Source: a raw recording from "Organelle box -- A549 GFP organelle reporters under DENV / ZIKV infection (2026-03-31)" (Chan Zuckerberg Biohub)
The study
Live human lung adenocarcinoma cells (A549), each well carrying one GFP-tagged organelle marker, were imaged in 3D on a spinning-disk confocal under four conditions: two uninfected wells, one with Dengue virus and one with Zika virus.

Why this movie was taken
It is one uninfected control field (well B2) among many fields with the same marker, for comparison with the infected wells. It was not chosen for what it shows. Two grey panels show the same field. Left: GFP-tagged TOMM20, marking the mitochondrial outer membrane, as a maximum projection that may not span the cells' full depth (gamma 0.7, fixed contrast; the brightest parts can saturate). Right: label-free phase, one plane. There are only 4 frames, at 0, 6, 12 and 18 h after the first; cells can move, divide or detach unseen between them. In the infected wells, filming began a few hours after virus was added. Scale 0.352 µm per pixel; no scale bar is mentioned. No correction for bleaching, drift or focus was added. Fields of one well may overlap and are not independent replicates.

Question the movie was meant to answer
Without virus, what do the cells and their TOMM20-labelled mitochondria look like over 18 h, and what, if anything, changes?

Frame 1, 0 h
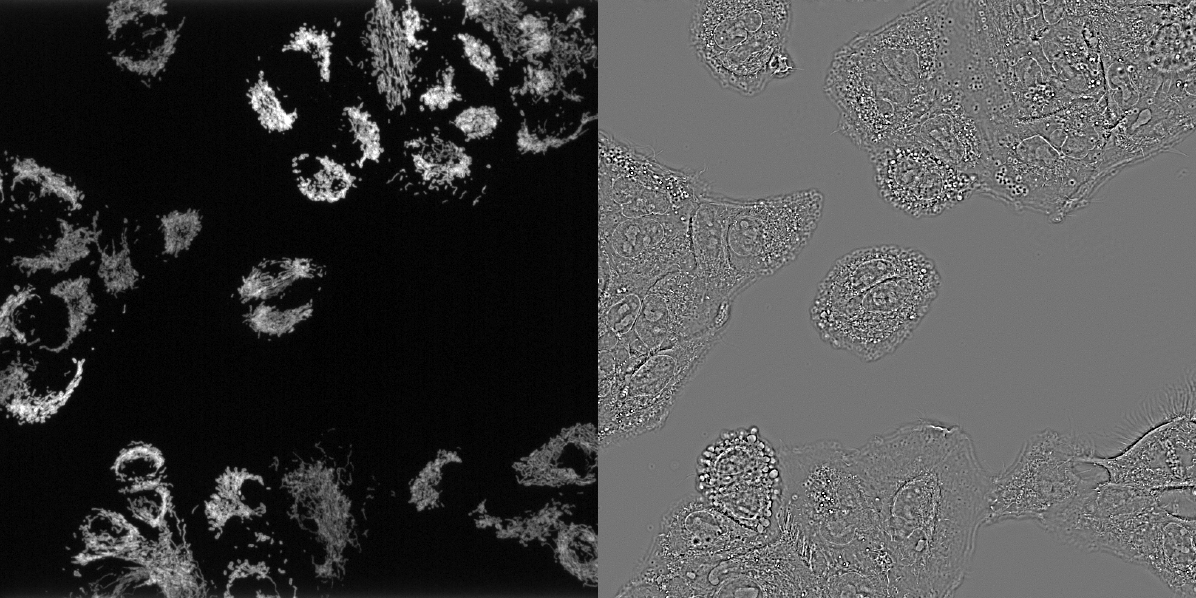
These A549 cells are lung epithelial cells that grow as adherent islands, each cell carrying a mitochondrial population that continually fuses, divides and moves along microtubules. GFP-tagged TOMM20, a receptor of the outer-membrane complex that imports mitochondrial proteins, reports where mitochondria are and how they are shaped, but not their membrane potential or respiration. In other work, dengue virus impairs mitochondrial fusion (PMC4696832) and Zika virus fragments mitochondria in neural cells (PMC7785723). This uninfected field helps show how much variation arises without virus.

At the start the culture is subconfluent and proliferating: flat cells form islands over about 60% of the field. At the lower-right island edge one cell is in mitosis: a chromosome plate about 14 µm long stands across it, TOMM20 is excluded from the clear spindle region, and fine retraction fibres mark the margin it has withdrawn. Such fibres form as cells release their adhesions to round up at mitotic entry (PMC9106588).

Elsewhere mitochondria gather around or beside the nuclei and thin out toward the cell margins. Their form already differs between cells: some hold long, roughly parallel threads, others compact, bright masses with short, thick profiles at their edges. Brightness may reflect tag expression or cell thickness as much as mitochondrial mass. The isolated central pair, with two facing mitochondrial groups and a border between the nuclei, is probably two daughters of an earlier division. A blebbed body in the lower island holds two nuclear outlines and two TOMM20 masses, so it is probably two adjoining cells, perhaps respreading daughters; stress is an alternative.

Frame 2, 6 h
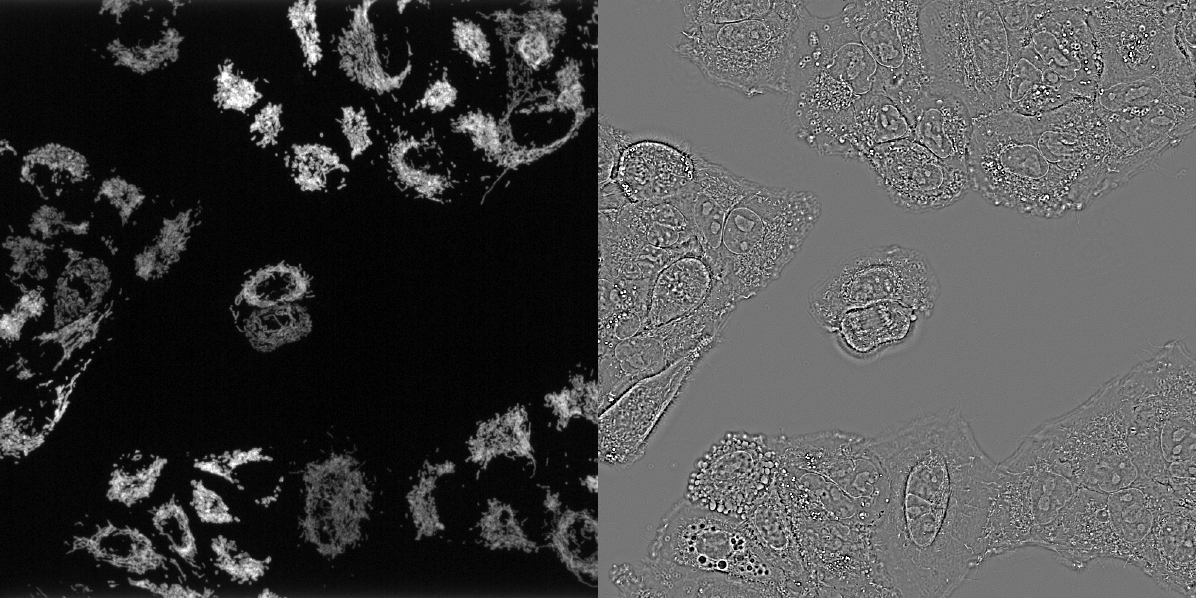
The uninfected culture is dividing as it spreads. The central pair is clearly two cells, and the lower one is in anaphase: it has drawn in behind a sharp border, two chromosome bands lie about 10 µm apart with a pale, striated spindle midzone between them, and its margin is beginning to indent. Its mitochondria form a shell around the spindle, while its flat partner keeps a ring around an intact-looking nucleus. In other work mitochondria are fully fragmented in metaphase and anaphase (PMC8595210), yet here many remain short threads. The dividing cell's dimmer TOMM20 may come from its rounded height, partly outside the projection, or from lower expression.

Two more cells in the left island have rounded up behind sharp borders, with clumped material inside and TOMM20 displaced from it, so they too are probably mitotic, though their stage is unclear.

At the lower right, the cell with the metaphase plate has gone and the edge is again a broad, flat sheet with interphase nuclei, so it probably finished dividing and its daughters respread; they cannot be traced individually. The upper outlying cell now touches its neighbours.

One blebbed cell remains, while the place beside it holds a flat cell without blebs, which argues against rapid death. The adjacent cell, which held only a couple of dark round inclusions at 0 h, now has ten or more, the largest about 2 µm across, perhaps vacuoles or lipid droplets. Most mitochondria elsewhere stay filamentous.

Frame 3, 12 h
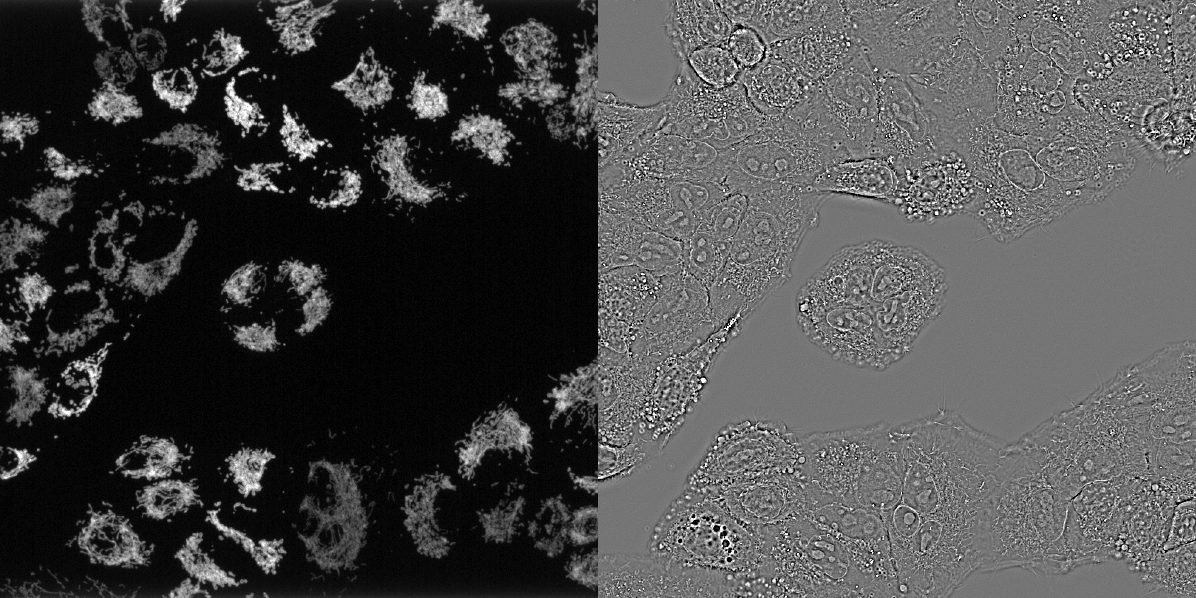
The central pair has become a compact island of four, with four nuclei and four separate TOMM20 masses. The lower cell was already in anaphase at 6 h, so it has completed that division, and its partner most probably divided unseen within these six hours. Migration of a neighbour into the group is less likely, because bare substrate still surrounds it. Such near-synchrony would fit sisters sharing a cell-cycle start. TOMM20 is now about equally bright in all four cells, so the dimness of the dividing cell at 6 h probably reflected its rounded shape more than weak tag expression. The mitochondria have moved from around the spindle and the partner's nucleus to dense caps on the nuclei's outer sides, away from the island's centre, suggesting each daughter inherited a share and repositioned it as it respread.

The left and upper islands have spread and migrated together into one continuous sheet, while the lower island stayed in place, so this is not field drift; cells now cover about 76% of the field. At the sheet's upper left, two small round neighbours with dim TOMM20 are probably new daughters, and at its upper right a rounded, out-of-focus cell with fine fibres at its base may be another mitotic cell.

The inclusion-filled cell persists without an obvious increase in its inclusions. The blebbed part of the lower island looks flatter, which weakens the case for death there, while another blebbed cell lies at the sheet's lower edge, so blebbing occurs in several uninfected cells.

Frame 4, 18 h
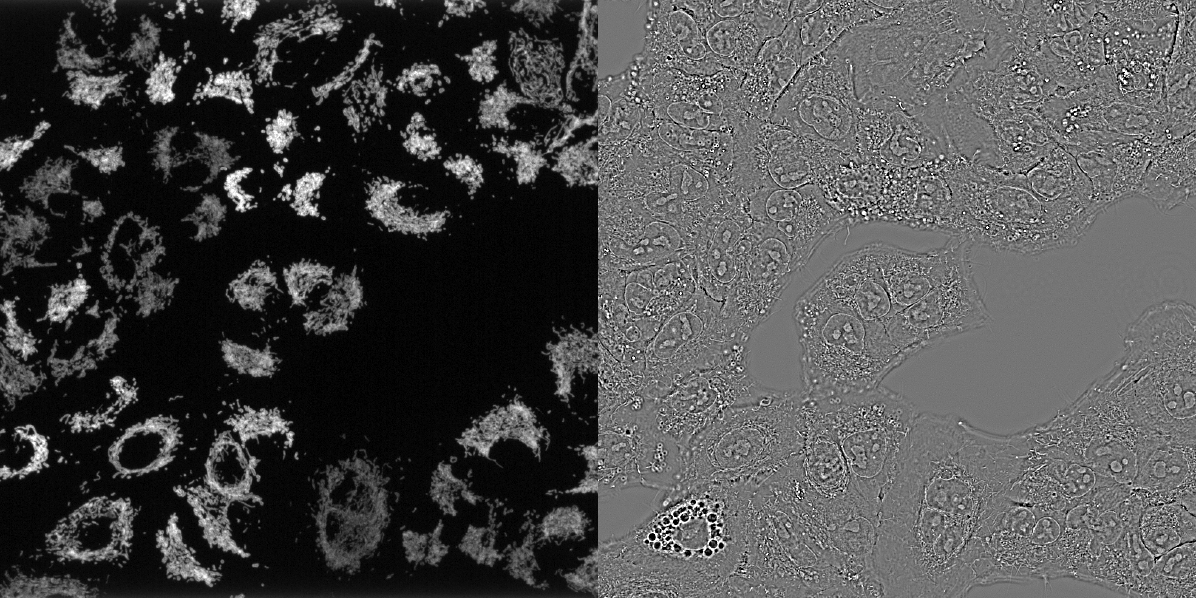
The uninfected cells continue to close their monolayer, now covering about 87% of the field: the four-cell island has changed from a compact disc to an angular patch with a broad lamella and meets the cells below and, by a narrow process, the sheet above. A bare pocket curves around its left and upper sides, while a much larger bare area remains open to its right, where the lower-right epithelium has advanced. This probably combines lamellipodial spreading with growth.

The four presumed daughters keep four TOMM20 masses, but the two on the right now curve more around their nuclei, consistent with redistribution as the cells flatten. The small round neighbours at upper left are no longer round, supporting recent division there, and the formerly blebbed part of the lower island is now flat, so those cells recovered or were replaced by spreading neighbours.

Differences in mitochondrial form persist: the four keep fine threads, while several granular cells above hold bright, thick, short or rounded mitochondria. Similar bright, coarse mitochondria were present in the upper island at 0 h, so this is a lasting difference between cells more than a new shift toward fission or swelling. High tag expression could add to the thick look, so fragment-like forms alone need not indicate infection.

The inclusions in the vacuole- or lipid-laden cell have multiplied to about 20 and now ring its probable nucleus; the largest are still about 2 µm across. Its mitochondria persist. Stress is plausible; death is not shown.

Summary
A549 cells build an epithelial sheet by spreading, migrating and dividing, while their mitochondria are repositioned as each cell changes shape. At 0 h the cells formed separate islands over about 60% of the field, with TOMM20-labelled mitochondria as threads in some cells and dense, coarse masses in others; one cell at the lower right stood in metaphase, with retraction fibres at its edge. By 6 h that edge was flat again, the upper outlying cell had joined its neighbours, the lower cell of the central pair was in anaphase, and two rounded cells in the left island were probably also mitotic. By 12 h the pair had become four cells with four mitochondrial masses, and the left and upper islands had merged. By 18 h the four-cell island had flattened and met cells above and below, and cells covered about 87% of the field, with one large bare area and a few pockets left. One cell accumulated round inclusions, few at 0 h and about 20 at 18 h, with its mitochondria still labelled.

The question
The movie answers this partly. Without virus, the cells mostly stay attached, divide, and the sheet becomes more complete. Mitochondria are mainly filamentous and perinuclear, but cells differ in network density, shape and TOMM20 brightness in every frame, and the bright, coarse form of several upper cells was present from the start. The clearest change is redistribution with cell shape and division in the central lineage: facing groups (0 h), a ring around one nucleus and a shell around the sister's spindle (6 h), outer caps (12 h) and more curved masses (18 h). No field-wide fragmentation or TOMM20 loss is apparent. Rounded mitotic cells and new daughters can look dim, and blebbed cells occur in several uninfected fields, so neither sign alone indicates infection. Six-hour gaps hide most divisions and mitochondrial dynamics, TOMM20 does not report function, and one field cannot define the uninfected range or show any virus effect.

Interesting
1. The four daughters keep mitochondria on the outer sides of their nuclei at 12 h, less strictly at 18 h. Free edges may orient the microtubules or centrosomes. I am confident of the layout but not the cause. Imaging every few minutes with microtubule and centrosome labels, plus brief nocodazole, would test it.

2. The inclusions in the lower-left cell increase from a few at 0 h to about 20 around its probable nucleus at 18 h, while the largest stay near 2 µm. They may be lipid droplets, swollen endolysosomes or macropinosomes. Accumulation is clear in the single imaged plane, but identity is unknown. BODIPY, LAMP1 and dextran uptake would distinguish these, and a viability dye would test for death.

3. The broad, dim flat cell at lower centre appears to hold three nuclei, one large and two smaller, within one TOMM20 territory, most clearly from 6 h on. Because this layout persists, a multinucleate cell after failed or abnormal division is more likely than a passing overlap, but cell borders are faint. Membrane and DNA labels in 3D, with lineage tracking, would decide.

